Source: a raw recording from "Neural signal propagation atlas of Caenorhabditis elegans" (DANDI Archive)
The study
The authors activate single head neurons one at a time with a cell-sized two-photon spot, usually about every 30 s, while imaging calcium across the head, to map how activity passes between neurons and compare this with the anatomical wiring.

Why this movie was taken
It is a short excerpt from one of many such recordings, collected to cover many neuron pairs; it was not chosen for what it shows. The animal is an immobilized, awake L4 larva, wild-type background (AML462), with nuclear GCaMP6s (brighter with more calcium) and the light-activated actuator GUR-3/PRDX-2 throughout its neurons. Left: fluorescence; small spots are neuronal nuclei. Right: change relative to the first 7 s, orange up, blue down, saturating at ±60%, each frame averaged with the one before. Each frame is a maximum projection of about 25 planes, so depth is lost; 2 volumes/s, 0 to 58.99 s. One pulse is aimed at neuron IL1VR at 7.6 to 8.1 s; a drawn ring marks the aim from 3 s before and is red during the pulse. Motion and bleaching are uncorrected: movement gives paired orange and blue edges, and a flash only during the pulse may be laser artefact. Scale not recorded; the view may be rotated or mirrored.

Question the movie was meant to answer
Does calcium change in the targeted neuron or in any others after the pulse, and if so where, when and in which direction?

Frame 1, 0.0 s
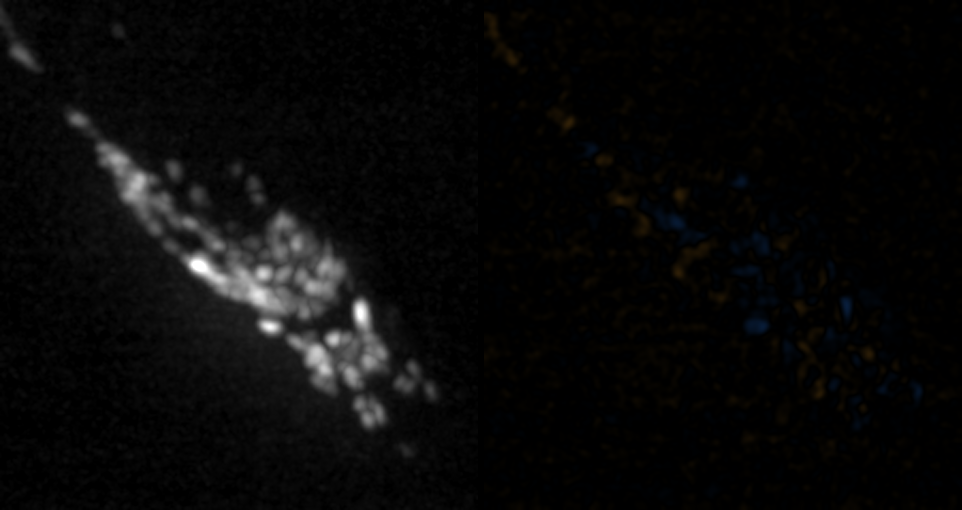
This is the head nervous system of an L4 worm, awake but immobilized. Neuronal nuclei crowd into ganglia around the nerve ring, the neuropil where most head neurons exchange signals through chemical synapses, gap junctions and neuropeptides. The sparse gap between the two nuclear clusters is probably the ring. The smaller cluster would then be the anterior ganglion, and the larger one the lateral and ventral ganglia, tapering into the retrovesicular ganglion and ventral cord. Nuclear GCaMP6s reports each cell's calcium slightly late and smoothed, and resting brightness also depends on expression and on overlap in depth, so the brightest nuclei are not necessarily the most active.

The target, IL1VR, is one of six inner labial IL1 neurons, known from other work as mechanosensory, glutamatergic cells that contact head motor neurons and muscle. Light acting through GUR-3/PRDX-2 should depolarize it, testing whether its activity reaches partners such as the RMD neurons.

No pulse has been given, so the network is at baseline. A few nuclei, including an isolated one along the edge of the larger cluster, sit slightly below their own 7 s average. These deviations are weak, scattered and mixed in sign, so they fit spontaneous fluctuation or small movements rather than a coordinated event.

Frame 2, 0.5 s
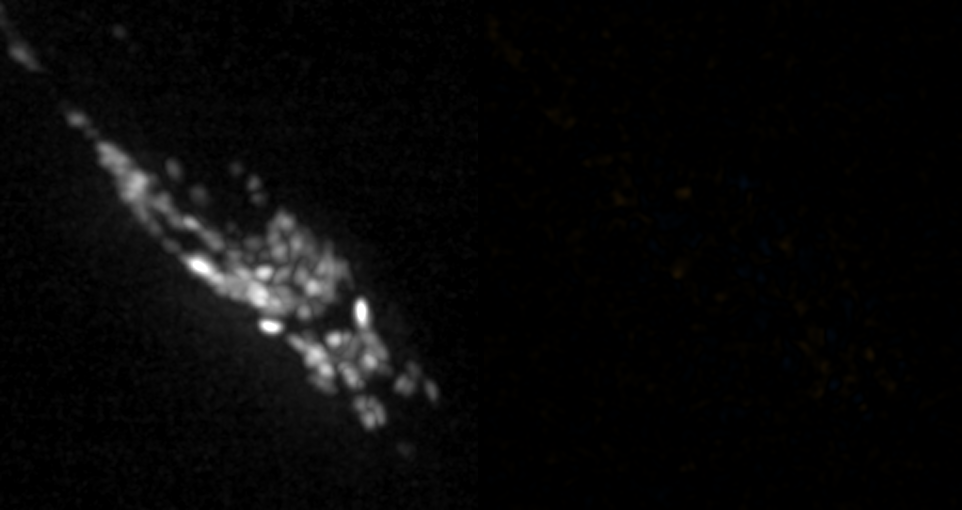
The network stays at baseline, and IL1VR has not yet been stimulated. The weak dips in the first volume have almost vanished half a second later, and the isolated nucleus beside the larger cluster is now brighter, as is the elongated nucleus at the near end of the smaller cluster.

These reversals are probably not calcium events. Nuclear GCaMP6s usually rises and falls over seconds, because calcium must reach the nucleus and then unbind slowly from the sensor. Small changes spread over many unrelated nuclei and reversing within one volume fit slight tissue movement or a shift in how the planes sample each nucleus. This makes spontaneous activity, which I allowed for at 0.0 s, the less likely explanation. The near-blank change map also averages the two volumes, so opposite deviations partly cancel.

A real response to the pulse should therefore fill a whole nucleus and persist over several volumes.

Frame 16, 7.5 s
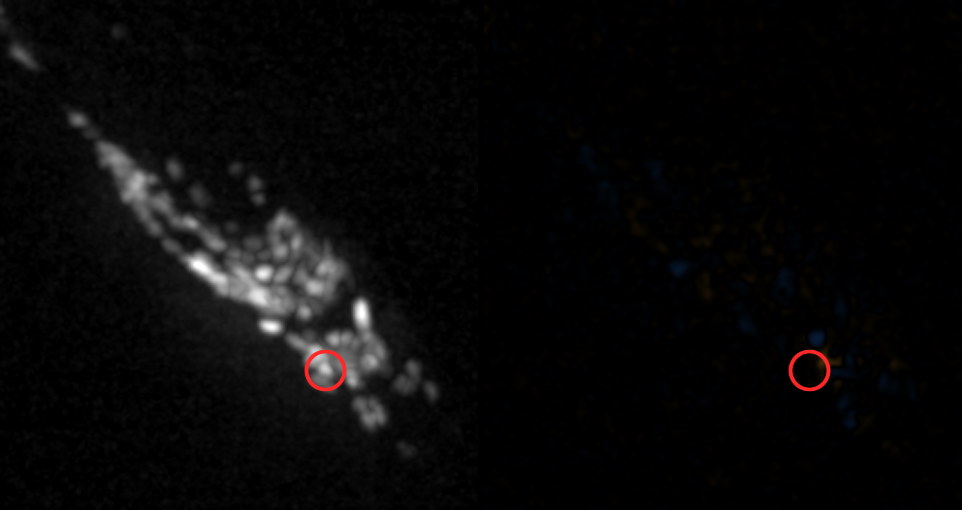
IL1VR is only now being driven: the pulse begins around this volume, and its nucleus shows no clear calcium change. That is expected, because GUR-3/PRDX-2 must first depolarize the cell, and the nuclear sensor follows later. The aim falls in the smaller cluster, which supports reading it as the anterior ganglion, where IL1 cell bodies lie.

The network is not perfectly still beforehand. Several nuclei around IL1VR rose slightly near 3 s, returned to baseline, and were weakly below it by 6.5 s, before the light. The nucleus between IL1VR and the presumed ring remains dim now, as does a bright nucleus along the edge of the larger cluster. These dips cannot be attributed to stimulation. Neighbours changing together, with mixed rises and falls elsewhere, probably reflect slight tissue displacement, although slow spontaneous calcium decline remains possible for the persistently dim nuclei. The faint rise at the target's margin, toward the interior of the smaller cluster, was absent at 6.5 to 7.0 s. This volume overlaps the start of the pulse, so that rise is probably laser light rather than an early response.

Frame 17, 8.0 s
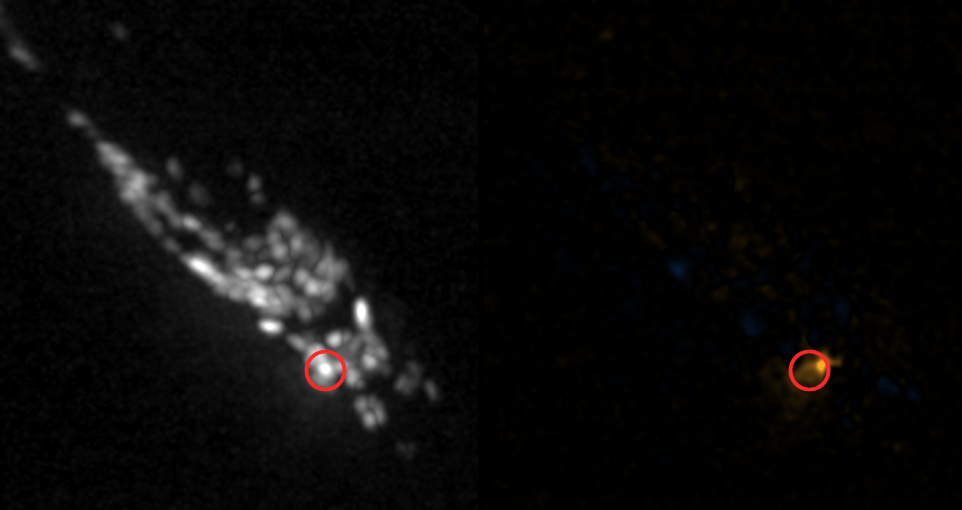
IL1VR is now late in its light pulse, and fluorescence has risen sharply at its position. The targeted nucleus is about half as bright again as it was half a second ago, and the increase fills much of the aimed spot. GUR-3/PRDX-2 may already be depolarizing the cell and letting calcium in, but this frame cannot show that. The laser is still on for part of this volume, and the weak glow spreading past the nucleus into nucleus-poor tissue could be light from the pulse or blur from a brightening cell. Persistence after 8.1 s would favour calcium.

The strongest relative rise sits at the side of the target toward the interior of the smaller cluster, where a dim structure adjoins IL1VR and where the faint rise at 7.5 s began. Both volumes overlap the pulse, so laser light explains them most simply. It also means the spot probably reaches beyond IL1VR's nucleus, so a neighbouring cell could be driven directly.

No other neuron shows a clear response. The dim nucleus between IL1VR and the presumed ring has nearly returned to baseline, while the one along the larger cluster's edge stays low, as before the pulse.

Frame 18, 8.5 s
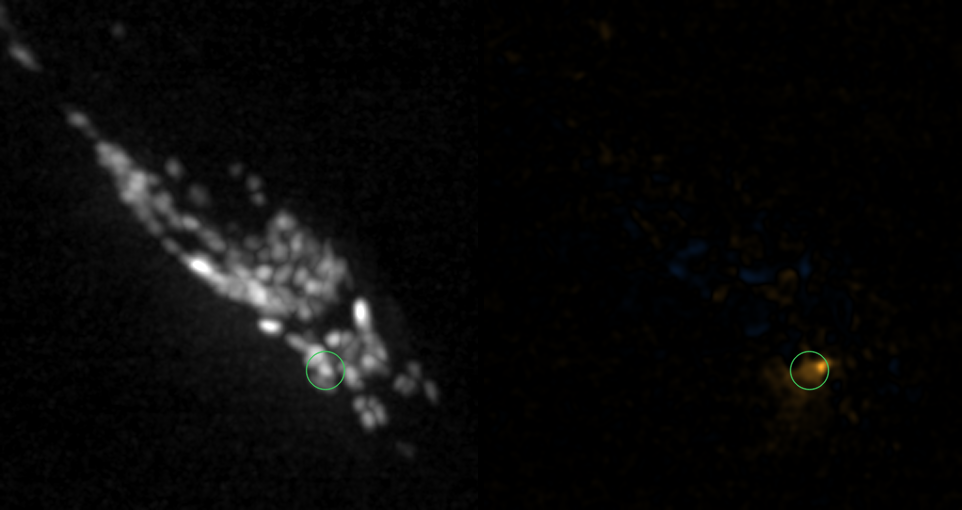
IL1VR is no longer being illuminated, and its nucleus has dimmed sharply within one volume of the pulse ending. Nuclear GCaMP6s is unlikely to clear that fast, so much of the 8.0 s brightening, including the weak glow outside the nucleus that has now faded from the fluorescence, was probably light from the pulse itself. The nucleus is still distinct, and a smaller calcium rise may remain beneath that flash. The strong increase in the change map does not settle this, because it averages in the pulse volume; the next volumes, free of laser light, will be the real test.

No other neuron responds clearly. Several nuclei in the larger cluster read slightly low, but as thin crescents beside small rises, which fits slight tissue displacement better than synaptic inhibition spreading from IL1VR. The bright nucleus along that cluster's edge, low since before the pulse, is back near baseline, so its dip was not a lasting decline.

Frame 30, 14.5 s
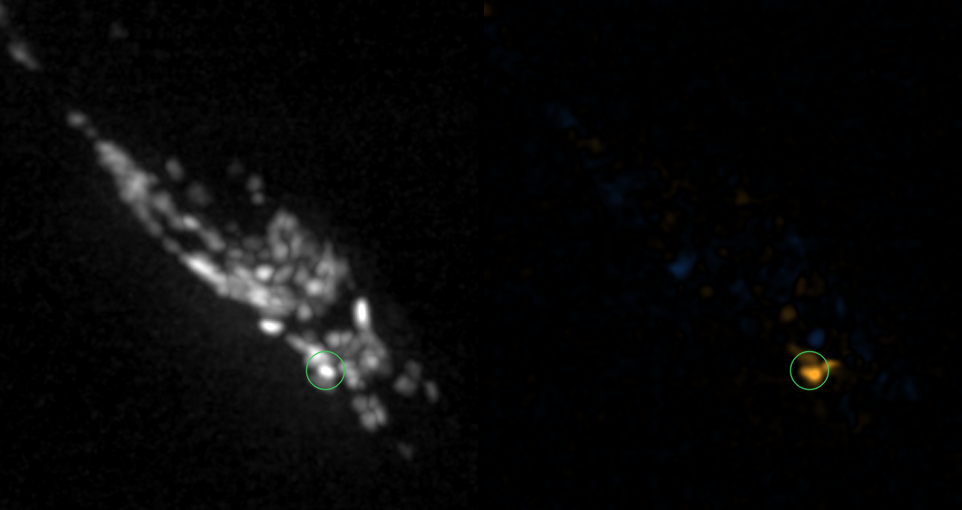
IL1VR now shows a convincing calcium rise, built up after the light had gone. The 8.0 s brightening was mostly laser light, since the nucleus was at baseline at 8.5 s. A small rise of about 10% was present from 9.0 s, grew slowly, and steepened from about 12.5 s. A rise that builds over laser-free volumes fits delayed calcium accumulation. GUR-3/PRDX-2 signalling probably outlasts the light, with nuclear entry and the sensor adding lag. In other recordings of this dataset, targeted RMDVR, SMDDL, AIYR and SAADL also flash and then rise slowly over several seconds, which favours the actuator over network feedback.

IL1VR is not alone. The dim structure at its margin, toward the interior of the smaller cluster, is raised by about 9 s and strengthens to 14.5 s, without a matching dim edge. Brightness there before the pulse was only laser overlap. The bright nucleus adjoining IL1VR toward the presumed ring also begins to rise. Stray light, coupling or synaptic input could drive either. A dim nucleus on the far side of the larger cluster is perhaps 20% up, barely above its noise. The bright nucleus along that cluster's edge is low again, but it has repeatedly dipped and recovered, so inhibition is not a safe reading.

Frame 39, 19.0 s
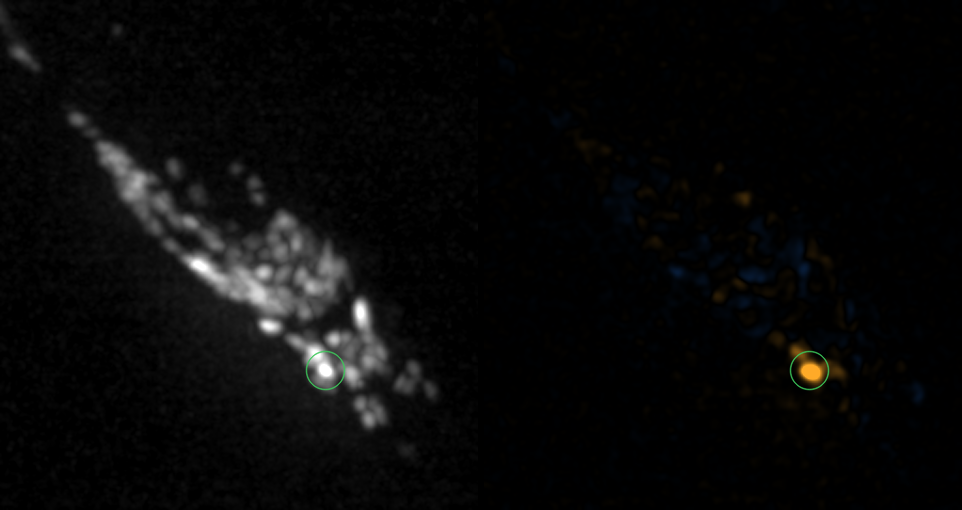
IL1VR keeps accumulating calcium more than ten seconds after the pulse. The rise that filled only part of its nucleus at 14.5 s spreads across the whole nucleus by about 17 s and holds to 19 s, at or near the map's 60% ceiling, so a plateau cannot be told from a further climb. This slow, sustained course strengthens the case for a real calcium response, probably GUR-3/PRDX-2 signalling that outlasts the light.

The bright nucleus adjoining IL1VR toward the presumed ring is now up by about a quarter. Its increase has its own peak, separated from IL1VR's, whereas the target's glow fades quickly on the opposite side, so blur alone does not explain it. It may share the stimulus through stray light, or receive IL1VR's signal. The dim structure at the inner margin peaked earlier, around 13 to 15 s, and is already fading.

The more distant small nucleus toward the presumed ring has largely faded, so it is a weak candidate. The compact nucleus along the far side of the larger cluster is up by about a third to a half, a better candidate for a downstream or spontaneous rise. Some larger-cluster nuclei dim from about 16 s, including a bright central one, but they change together beside curved rises, so slight displacement is likelier than inhibition.

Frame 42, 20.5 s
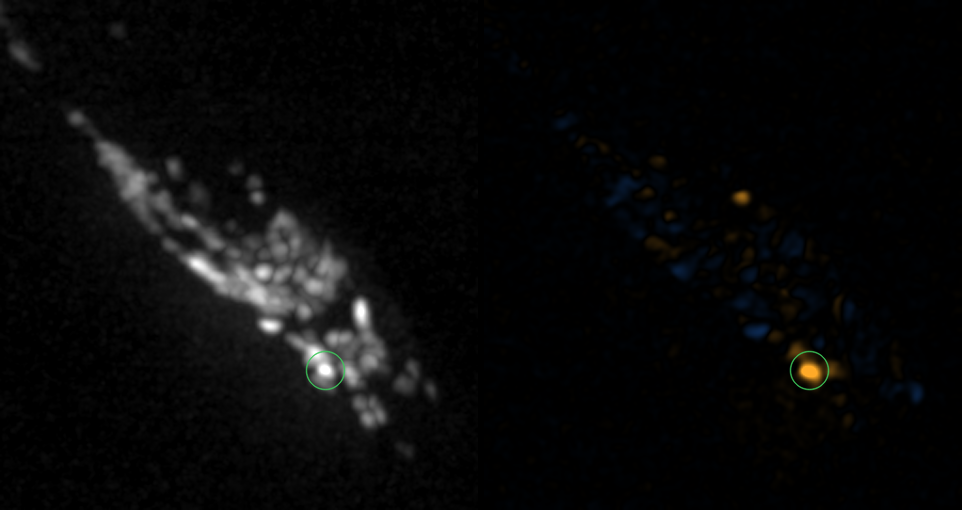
A second, distant neuron now shows a credible calcium rise while IL1VR stays high. The compact nucleus along the far side of the larger cluster was already creeping up from about 14 s, and between 20.0 and 20.5 s it steps to about twice its resting brightness, filling out as a whole spot without a matching dim edge. The dim nucleus beside it does not change, so displacement is unlikely. The slow climb overlaps IL1VR's own rise, and the steeper phase comes about 12 s after the pulse, so slow or multi-step signalling from IL1VR is possible. Spontaneous activity is equally plausible in an awake animal, and one trial cannot separate them.

IL1VR remains at or near the map's ceiling, with at most a slight fall from its 17 to 20 s level, so its calcium load is outlasting the pulse by many seconds. The nucleus adjoining it stays raised too.

The dimming is less convincing. The central nucleus that was low at 19.0 s has largely recovered, and the elongated nucleus near the presumed ring shows paired bright and dim edges, a sign of slight movement. The bright nucleus between IL1VR and the larger cluster dims progressively, but off-centre, so inhibition remains doubtful.

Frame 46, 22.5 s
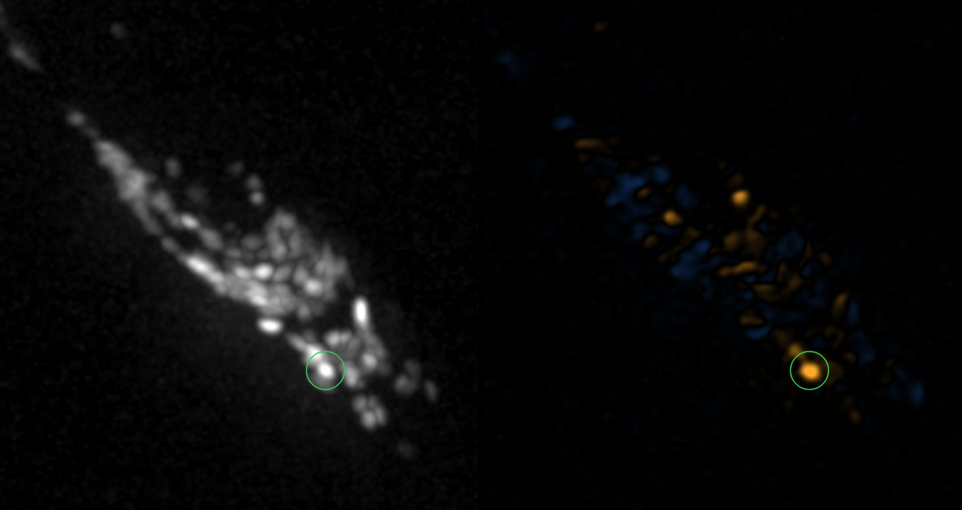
IL1VR still holds a high calcium load about 14 s after the pulse, but has probably just begun to clear it. Its nucleus remains at or near the map's ceiling, which hides small changes, yet its fluorescence has slipped slightly from the 17 to 20 s level across several volumes, and the strongest core and halo have shrunk. Influx is probably starting to fall behind pumping and buffering, although a slight tissue shift could add to the drop. The second neuron, along the far side of the larger cluster, has paused at about twice its resting brightness and stays a compact spot. This persistence supports a real calcium rise without showing that IL1VR caused it.

A third nucleus, in the larger cluster where it narrows away from IL1VR, brightens gradually from 20.5 s and more clearly at 22.5 s. It could be a late network response or spontaneous activity, but nearby dim bands make displacement a serious alternative.

The tissue does seem to be shifting, as curved rises and dips spread through the larger cluster together. The bright nucleus between IL1VR and that cluster now shows paired bright and dim edges, so its earlier dimming was probably movement, not inhibition.

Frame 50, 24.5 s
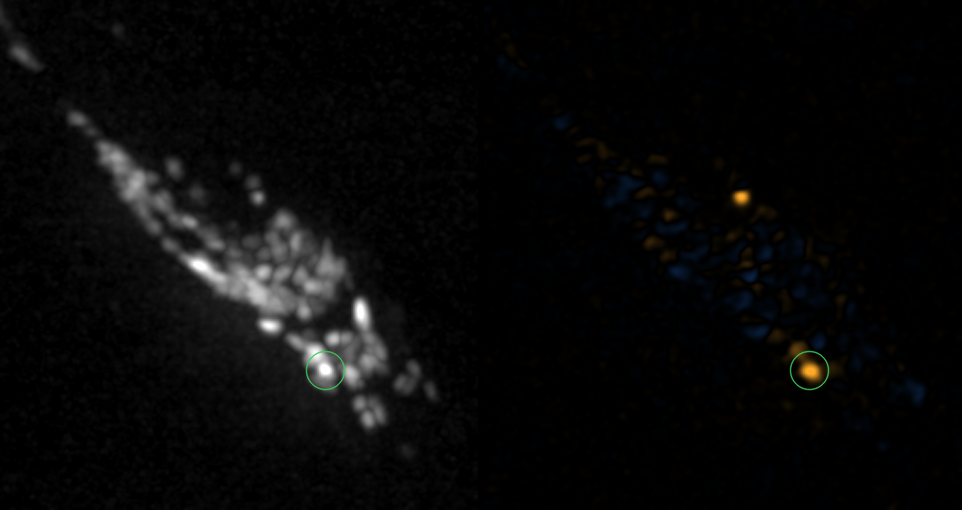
The second neuron, on the far side of the larger cluster, is still gaining calcium while IL1VR keeps most of its load about 16 s after the pulse. The second nucleus brightens further from 22.5 to 24.5 s, to well over twice its resting brightness, so its pause at 22.5 s was not a plateau. Its spot stays compact and keeps rising as the curved rises across the larger cluster fade, which makes displacement an unlikely cause. Influx still outpacing clearance, or slow nuclear and sensor filling, could explain the climb; a link to IL1VR remains unproven.

The third nucleus does the opposite, fading along with that surrounding pattern. Its rise was therefore probably movement or a brief spontaneous event, weakening it as a late response.

IL1VR stays slightly below its peak without falling further, so clearance is so far very slow. The nucleus adjoining it toward the presumed ring remains up by about a quarter. Its increase peaks separately from IL1VR's, so it is a real rise in a neighbouring cell, either driven by the same light or a close partner.

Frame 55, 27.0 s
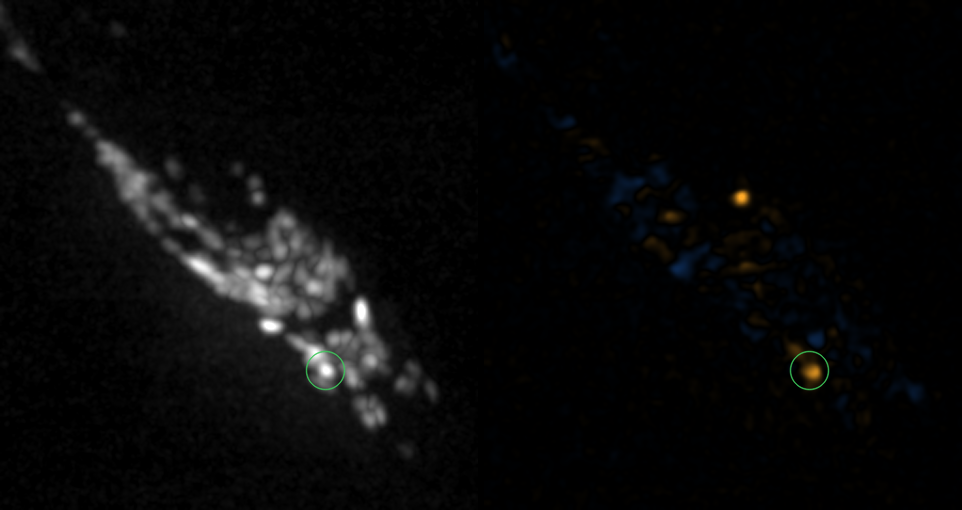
IL1VR is now clearing its calcium more quickly, about 18 s after the pulse. Its nucleus falls from near the map's ceiling at 25.0 s to a clearly weaker rise by 26.0 s and stays lower to 27.0 s, though still well above baseline. Influx has probably fallen further below pumping and buffering as GUR-3/PRDX-2 signalling wanes. The remaining rise sits slightly off-centre, so tissue displacement may exaggerate the drop.

The second neuron, on the far side of the larger cluster, stays high apart from brief dips around 25.5 s. Its calcium is therefore not simply tracking IL1VR's decline. Slower clearance, persistent downstream activity or an independent spontaneous event could each explain this.

The adjoining nucleus toward the presumed ring begins to decline a little after IL1VR. It keeps its own peak of increase, so it follows IL1VR as a separate cell rather than as blur, which fits a shared stimulus or close coupling. The third nucleus rises again at 25.5 s and then weakens amid shifting bright and dim bands, so it still does not qualify as a response.

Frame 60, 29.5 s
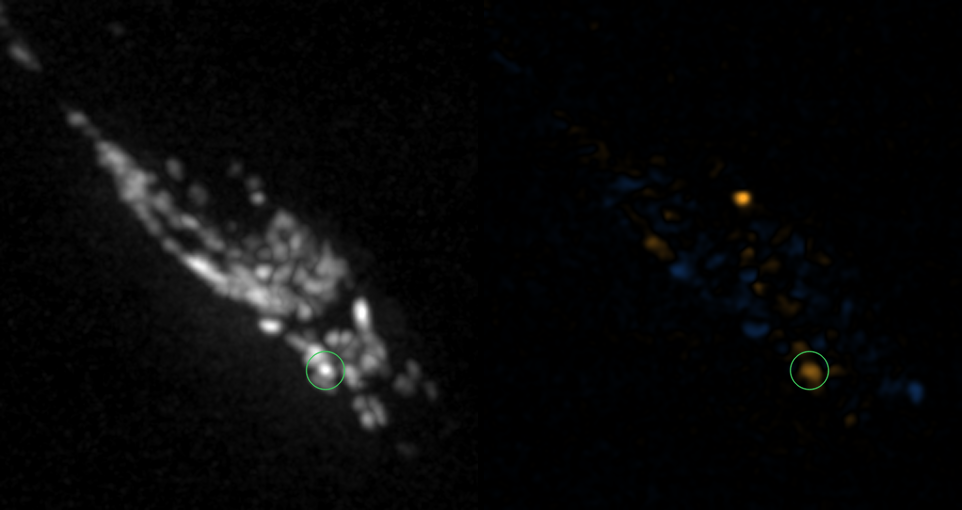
IL1VR continues to clear calcium slowly, about 21 s after its pulse. Its nucleus loses intensity gradually from 27.0 to 29.5 s but stays above baseline, and the remaining rise is now better centred in the target. That makes displacement a less likely cause of the decline than it seemed at 27.0 s. Pumps and buffers are probably outpacing a waning influx, with nuclear GCaMP6s smoothing the fall.

The second neuron, on the far side of the larger cluster, does not follow: it stays compact and strongly elevated in every volume. The two cells' calcium has now clearly diverged, so ongoing drive from IL1VR is not needed in any simple, proportional way. Slow clearance, a self-sustained state or independent spontaneous activity all remain possible.

One decrease deserves attention. A compact nucleus at the far end of the smaller cluster has been fading steadily since around the pulse and is now down by about a third, while its nearest neighbours are unchanged. Bleaching across the field is only a few percent, so it cannot explain this. A slow calcium decline or movement of that nucleus out of the imaged depth could, and the gradual onset does not tie it to IL1VR. The bright nucleus between IL1VR and the larger cluster dims only slightly and repeatedly, which fits displacement.

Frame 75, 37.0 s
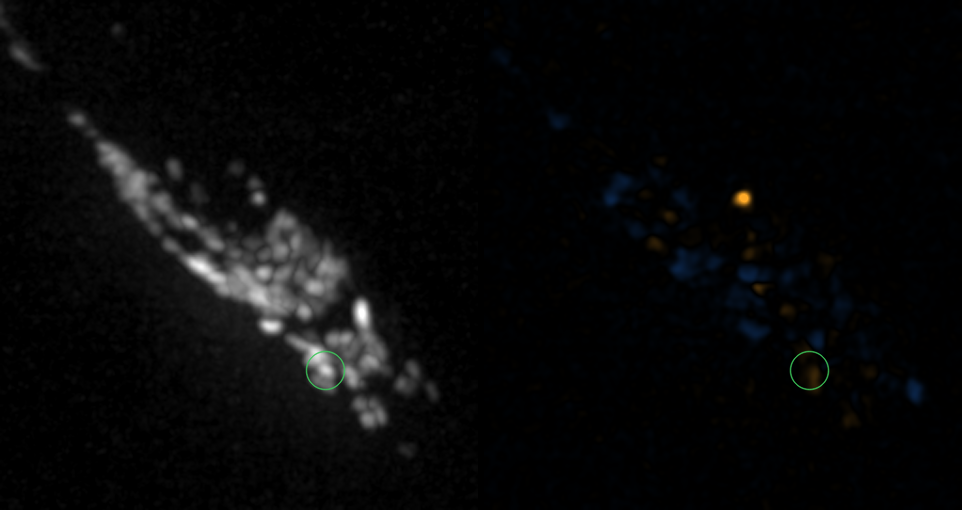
IL1VR has now cleared most of its calcium, about 29 s after the pulse. Its rise wanes from 29.5 to 33.0 s, holds at a low level to 36.0 s, and by 37.0 s only a faint strip remains on one side of the nucleus. The slow part fits pumps and buffers removing calcium as influx subsides. The last, quicker step may be partly tissue shift, because the remnant is off-centre.

The second neuron, on the far side of the larger cluster, remains compact and strongly raised throughout, and is if anything brighter at 37.0 s. Slow sensor clearance alone now explains this poorly, since IL1VR's nucleus recovered with the same sensor. Continued calcium entry, from a long-lasting active state or other inputs, is more likely, and IL1VR as its trigger remains unproven. A dim nucleus in the narrowing part of the larger cluster has also stayed about a quarter up. The rise fills its nucleus, so it is a tentative further candidate.

Weak dimming is more widespread across the larger cluster, where a few percent of bleaching plus displacement probably explains most of it. The nucleus at the smaller cluster's far end is now down by about 40%, far beyond bleaching. A slow calcium decline or a change in its depth remains possible, and neither points clearly to inhibition by IL1VR.

